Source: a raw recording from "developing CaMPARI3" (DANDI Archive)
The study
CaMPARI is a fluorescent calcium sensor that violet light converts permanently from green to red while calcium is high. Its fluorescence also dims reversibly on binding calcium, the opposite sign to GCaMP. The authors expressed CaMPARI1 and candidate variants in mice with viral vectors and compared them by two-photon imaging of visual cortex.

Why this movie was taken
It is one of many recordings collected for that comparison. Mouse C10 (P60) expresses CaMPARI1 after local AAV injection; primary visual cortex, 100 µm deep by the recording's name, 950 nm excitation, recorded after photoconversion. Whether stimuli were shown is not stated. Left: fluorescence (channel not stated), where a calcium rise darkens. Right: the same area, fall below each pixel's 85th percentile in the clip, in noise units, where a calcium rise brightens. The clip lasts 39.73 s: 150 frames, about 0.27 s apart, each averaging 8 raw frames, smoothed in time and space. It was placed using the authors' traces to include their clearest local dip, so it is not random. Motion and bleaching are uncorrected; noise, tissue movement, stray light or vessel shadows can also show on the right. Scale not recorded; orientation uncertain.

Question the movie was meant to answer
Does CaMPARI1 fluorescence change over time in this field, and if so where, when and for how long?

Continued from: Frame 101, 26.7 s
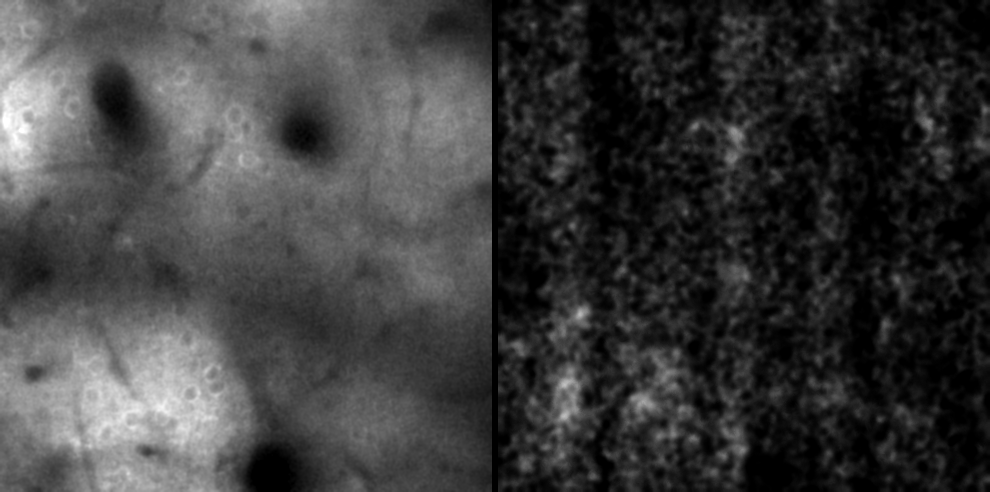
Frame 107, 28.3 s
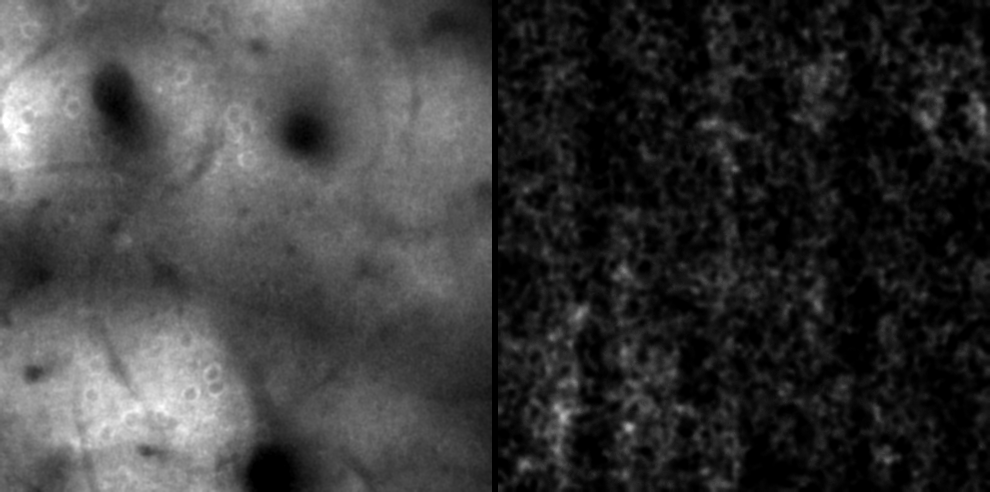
Neuropil in the lower patch is returning toward its bright reference level, leaving a few small sources. The broad dimming among its ring-shaped cells weakens from about 27.5 s and is mostly gone by 28.3 s. Cell rings keep their sharpness, so falling calcium, less absorbing blood or returning light fits better than a focus change.

Beside the thin vessel, the compact patch becomes a partial ring with a weaker centre by 27.2–27.7 s, then breaks up. This could be cytoplasmic calcium in an out-of-focus soma, but no clear cell ring matches it, and vessel movement competes. The spot at the patch's upper margin holds its place to 28.0 s and then weakens, which favours tissue over drifting bands. A speck lower down sharpens from 27.7 s; neurite or noise remains open.

Beside the central vessel, the dip thins into an oblique streak rather than a soma shape, weakening the earlier case for active cells there. The faint patch below that vessel also disappears. Dimming rises instead near the opposite edge by 28.3 s, without clear cell shapes.

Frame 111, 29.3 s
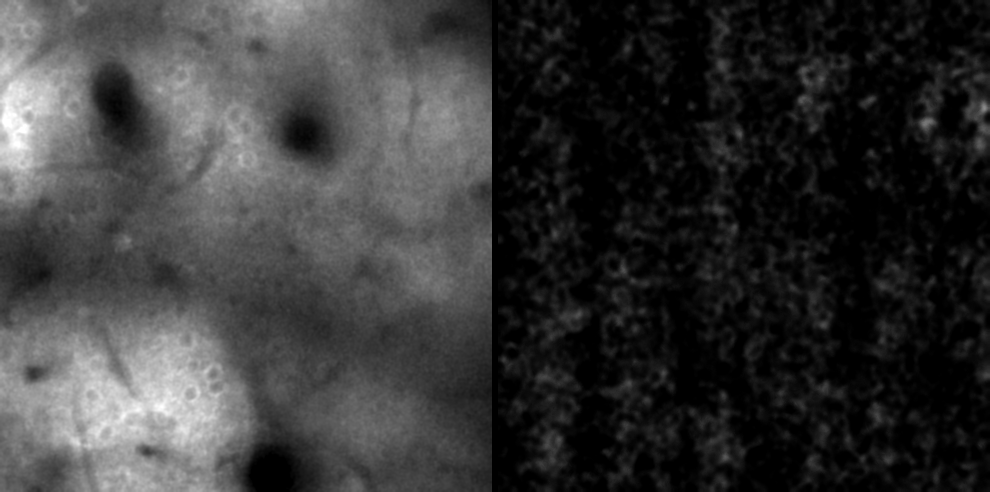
Neuropil in the lower patch has nearly returned to its bright reference level, and its small sources have settled with it. The dip beside the thin vessel weakens first and loses its core by 28.8–29.1 s. The speck lower down is nearly gone by 29.1 s, and the upper-margin spot leaves only a trace at 29.3 s. Local calcium may be clearing from small processes, but because all three fade with their surroundings, a shared light or focus change explains them almost as well. Straight-edged gaps still cut across the patch. The oblique streak beside the central vessel breaks up too, giving no sign of renewed firing there.

Dimming near the opposite edge instead holds its strength, forming a broken arc around a dark centre, wider than the visible cell rings. Local neuropil activity could maintain it against the wider brightening, but tissue or vessel movement competes, and no soma matches it. None of the previously active neurons shows a distinct new dip.

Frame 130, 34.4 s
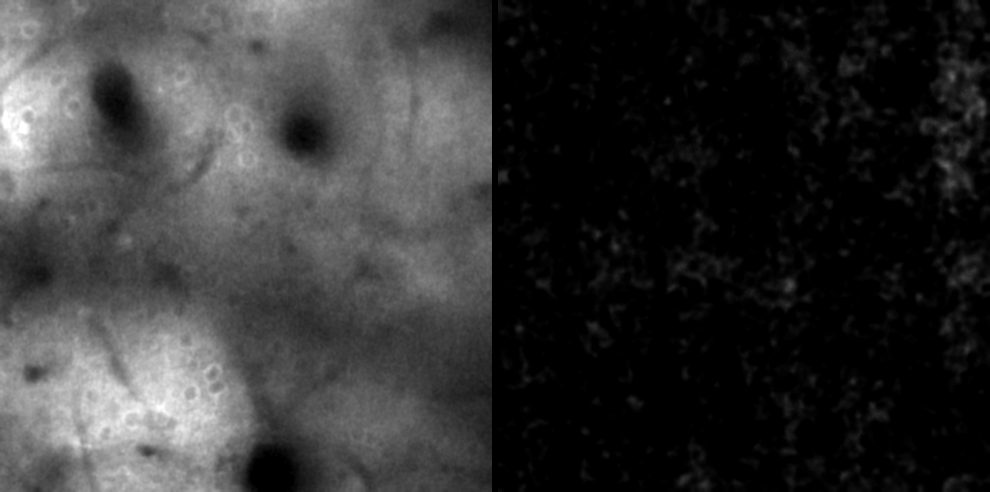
Most of the tissue settles toward its bright reference level, suggesting little detectable calcium entry. The lower patch loses nearly all its dimming by 34.4 s, and the previously active neurons show no clear new dip.

One ring-shaped cell beside the central vessel is a probable exception. A compact dip grows at its soma from about 30 s, peaks near 31.7 s at about 5% below neighbouring tissue and takes a ring shape with a weaker centre at 32–33 s, as expected for cytoplasmic sensor around a nucleus. It holds near 4% to about 33.9 s, then weakens to about 3% by 34.4 s, when the wider brightening hides it. A few spikes followed by slow calcium extrusion would fit. The dip is shallow, but it stays local while the field brightens, which a shared light change would not do.

Dimming near the opposite edge lasts throughout. Its dark centre fills by 32.0 s, so the earlier arc was probably not a lasting structure. It later narrows into a strip along the edge, while a small core on its inner side holds its place to 33.6 s and then fades. Sustained neuropil activity could outlast the wider recovery, but alignment with the edge makes tissue movement or uneven light at least as likely.

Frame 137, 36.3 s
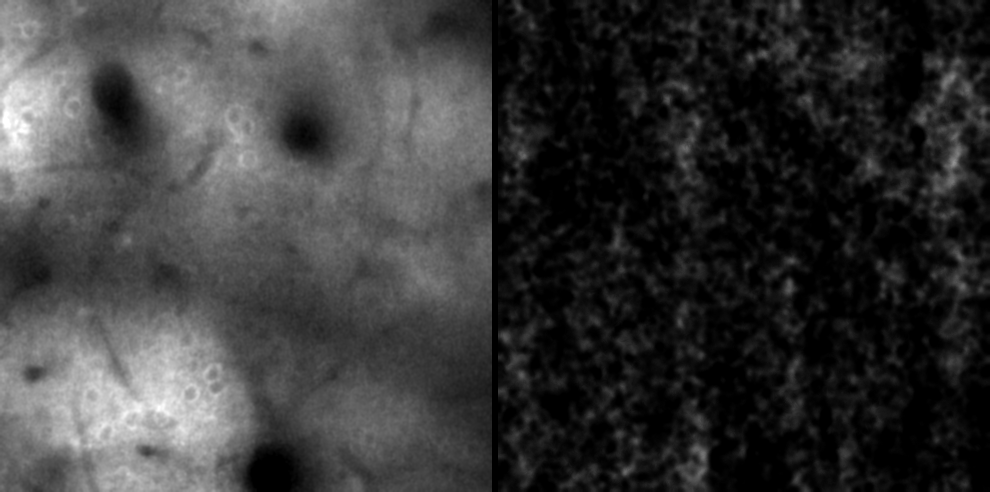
Neuropil across the field dims again after a quiet start, and shared synaptic calcium is now a serious candidate. Little changes until about 35.2 s; dimming then rises from 35.7 s and by 36.3 s covers both sensor-rich patches and the sensor-poor tissue between them. This repeats at about 12 s intervals through the clip. Other recordings from this dataset, including one made during visual stimulation, dim at the same phase of a 12 s cycle counted from the start of recording. A similar protocol, 4 s of drifting gratings with 8 s of grey, was used in other CaMPARI1 work (PMC9871923), and gratings reliably drive V1 neuropil (PMC5519560). A visual response is therefore probable though not recorded here. Blood volume could contribute, because gratings also lower the signal of calcium-insensitive GFP in V1 (PMC12119086). The straight bands crossing the tissue are a separate, steady imaging pattern.

Two small sources keep fixed positions. A speck smaller than a soma, well below the central vessel, is present throughout, so a neurite holding calcium is possible. Another spot, between that vessel and the opposite edge, emerges at 35.7 s and is clearer by 36.0 s, but it matches no ring-shaped cell. The strip along the edge persists, still unexplained.

None of the previously active neurons stands out above this background, giving no evidence of renewed firing.

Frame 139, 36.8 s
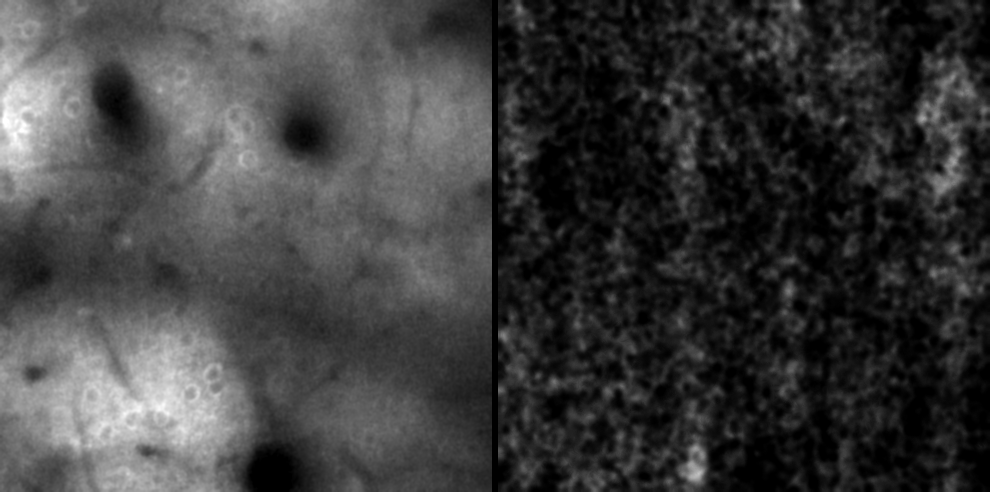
A source in the lower patch, beside the large vessel near the field's lower margin, is probably a neuron taking up calcium. Its dip strengthens at each step from 36.3 s, from about 2% to 5% below the neighbouring tissue, and by 36.8 s is a compact ring around a weaker centre, as expected for cytoplasmic sensor around a nucleus, while the band that held it becomes less distinct. No bright cell ring clearly marks the spot, so an out-of-focus soma or vessel movement remains possible. It lies about four soma widths from the first neuron, which stays quiet, so this is a different source.

Dimming also spreads through the gaps between bands and over sensor-poor tissue, as in the earlier field-wide falls. Shared synaptic calcium, absorbing blood or a light change could each do this. The strip at the opposite edge broadens into an uneven patch without cell shapes. The speck below the central vessel loses contrast against this background, weakening the neurite reading.

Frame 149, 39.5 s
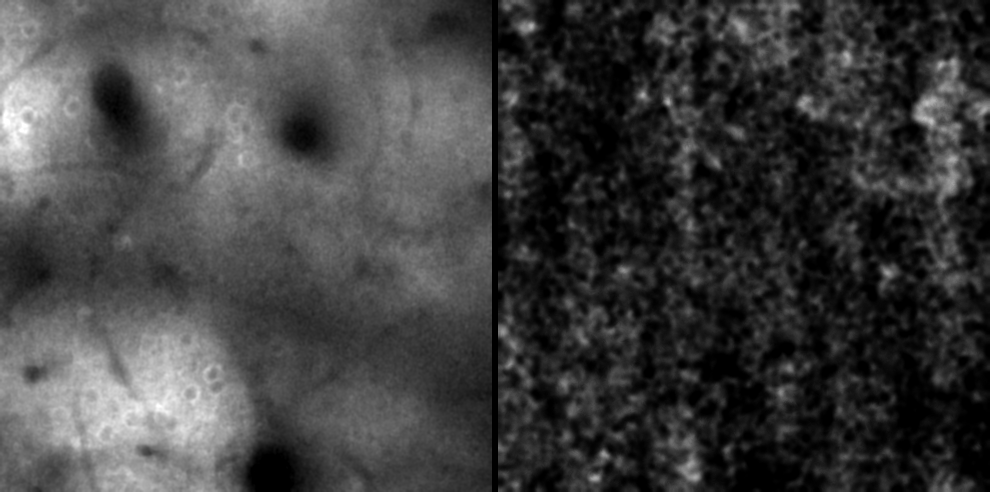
The source near the field's lower margin has probably begun clearing its calcium, but does not finish before the clip ends. Its dip peaks near 37.3 s at about 6%, then weakens and loses its ring form, leaving a patchy trace of about 4% at 39.5 s. Extrusion slowly overtaking entry would fit; cell rings in the lower patch show no consistent blurring, so a focus change is unlikely.

Two sources active at the start of the clip probably take up calcium again. The ring-shaped cell in the upper corner dims from about 37.9 s to about 5% by 39.5 s, and the soma-sized spot in the sensor-poor strip returns at its old place near 38.1 s, reaching about 6%. Both also dimmed in the first field-wide fall but not clearly in the two between, which could mean that they respond to one condition or simply fire irregularly.

Near the opposite edge, dimming condenses from 38.1 s into a core bordered by a thin vessel, and a hooked line around darker tissue. Neuropil activity seldom has such sharp borders, so vessel or tissue change is likelier. An elongated spot at the central vessel's margin, clear from 38.1 s, could likewise be vessel displacement.

Across the clip, the neuron beyond the elongated vessel, active at about 22–26 s, remains the strongest case for reversible calcium dimming.

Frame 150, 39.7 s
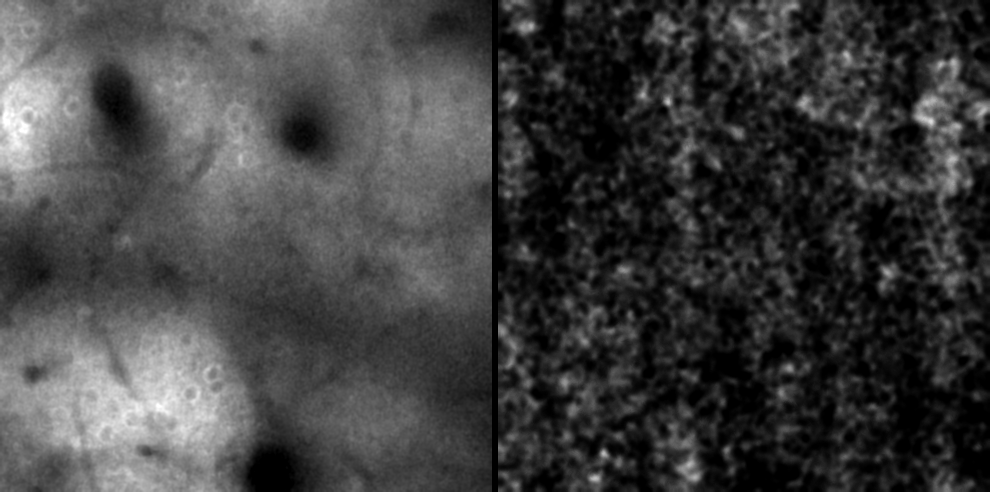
No neuron visibly starts or stops taking up calcium in this last 0.27 s. The differences are no larger than the usual flicker, and temporal smoothing makes neighbouring frames alike. The source near the lower margin keeps the same patchy trace beside the large vessel, and the upper-corner cell is still dimmed, so the return of both to rest is unseen. The core and hooked line near the opposite edge, and the spot at the central vessel's margin, also hold their shape, which separates them from fast noise but cannot tell slow tissue or vessel displacement from sustained neurite calcium.

The clip therefore ends with its main question largely answered for single cells: a few neurons probably dimmed and recovered over roughly 3–8 s, several of them together in the first seconds and others at separate times. The field-wide dimming came back about every 12 s, which suits shared neuropil responses to a repeated stimulus, although blood absorption or a timed light change is not excluded. Because the clip was placed around a clear dip, it cannot show how often these cells fire.

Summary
Neurons and their processes carry CaMPARI1. When a cell fires, calcium enters and binds the sensor, which dims; as calcium is cleared, brightness returns. A ring-shaped neuron in the lower patch was already dimmed at 0 s, peaked near 3.7 s at about 11% below its surroundings and recovered by about 6.7 s. It dipped again, to about 4%, at 20–22.5 s. A ring-shaped cell in the upper corner dimmed from about 1.6 s, recovered by 9.1 s and dimmed again from about 38 s. A soma-sized spot in the sensor-poor strip between the bright patches followed the same two episodes. A source below the elongated vessel dipped from about 11.7 to 18 s, a probable soma at the upper edge from 19.5 to about 23 s, and a ring-shaped cell beside the central vessel from about 30 to 36 s. The strongest event filled one neuron beyond the elongated vessel, reaching about 15% at 23.2 s and nearly gone by 26.7 s. A last source near the lower margin rose around 36.8 s without fully recovering. Between these events the whole field dimmed by 3–5% at the start and near 12, 24 and 36 s. Faint straight bands drifted over the tissue at constant strength throughout and are not neural.

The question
Largely yes. Fluorescence changes over time, and the clearest changes are local and reversible: the neuron beyond the elongated vessel is quiet at 21.6 s, 15% dimmer at 23.2 s, half recovered about 1.4 s later and near baseline by 26.7 s. The first neuron supports this, although its onset was missed. Four weaker sources probably dimmed and recovered over roughly 4–8 s. The tissue did not shift sideways and its cell rings kept their contrast, so focus or movement explains little. The field-wide falls are in proportion to local brightness, which rules out simple stray light but leaves neuropil calcium, blood absorption or excitation power. Firing was not recorded independently, and the chosen clip cannot give event rates.

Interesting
1. Active somata dim for seconds, longer than a brief spike should need. Sustained bursts could explain this, but CaMPARI1 also unbinds calcium slowly (PMC6202339). I am fairly sure of the duration but not the cause. Simultaneous patch recording, with single spikes and bursts, would separate them.

2. The field-wide dimming recurs about every 12 s, and five other recordings of this dataset, one of them made during visual stimulation, dim at the same phase of that cycle. This matches 4 s of drifting gratings and 8 s of grey, used in related work (PMC9871923), so stimulus-driven neuropil calcium is probable. Gratings also dim plain GFP in V1 through blood absorption (PMC12119086). I am confident of the rhythm and moderately confident that it is a visual response. The stimulus log, and the same recording with a calcium-insensitive fluorophore, would settle it.

3. Near the opposite edge, dimming persisted from about 28 s in changing arcs and hooked lines without matching somata, bordered by a thin vessel, and is still present at 39.7 s. Slow vessel dilation could cause it; neuropil calcium or uneven light could too. My confidence is low. A labelled plasma dye imaged alongside would distinguish these.

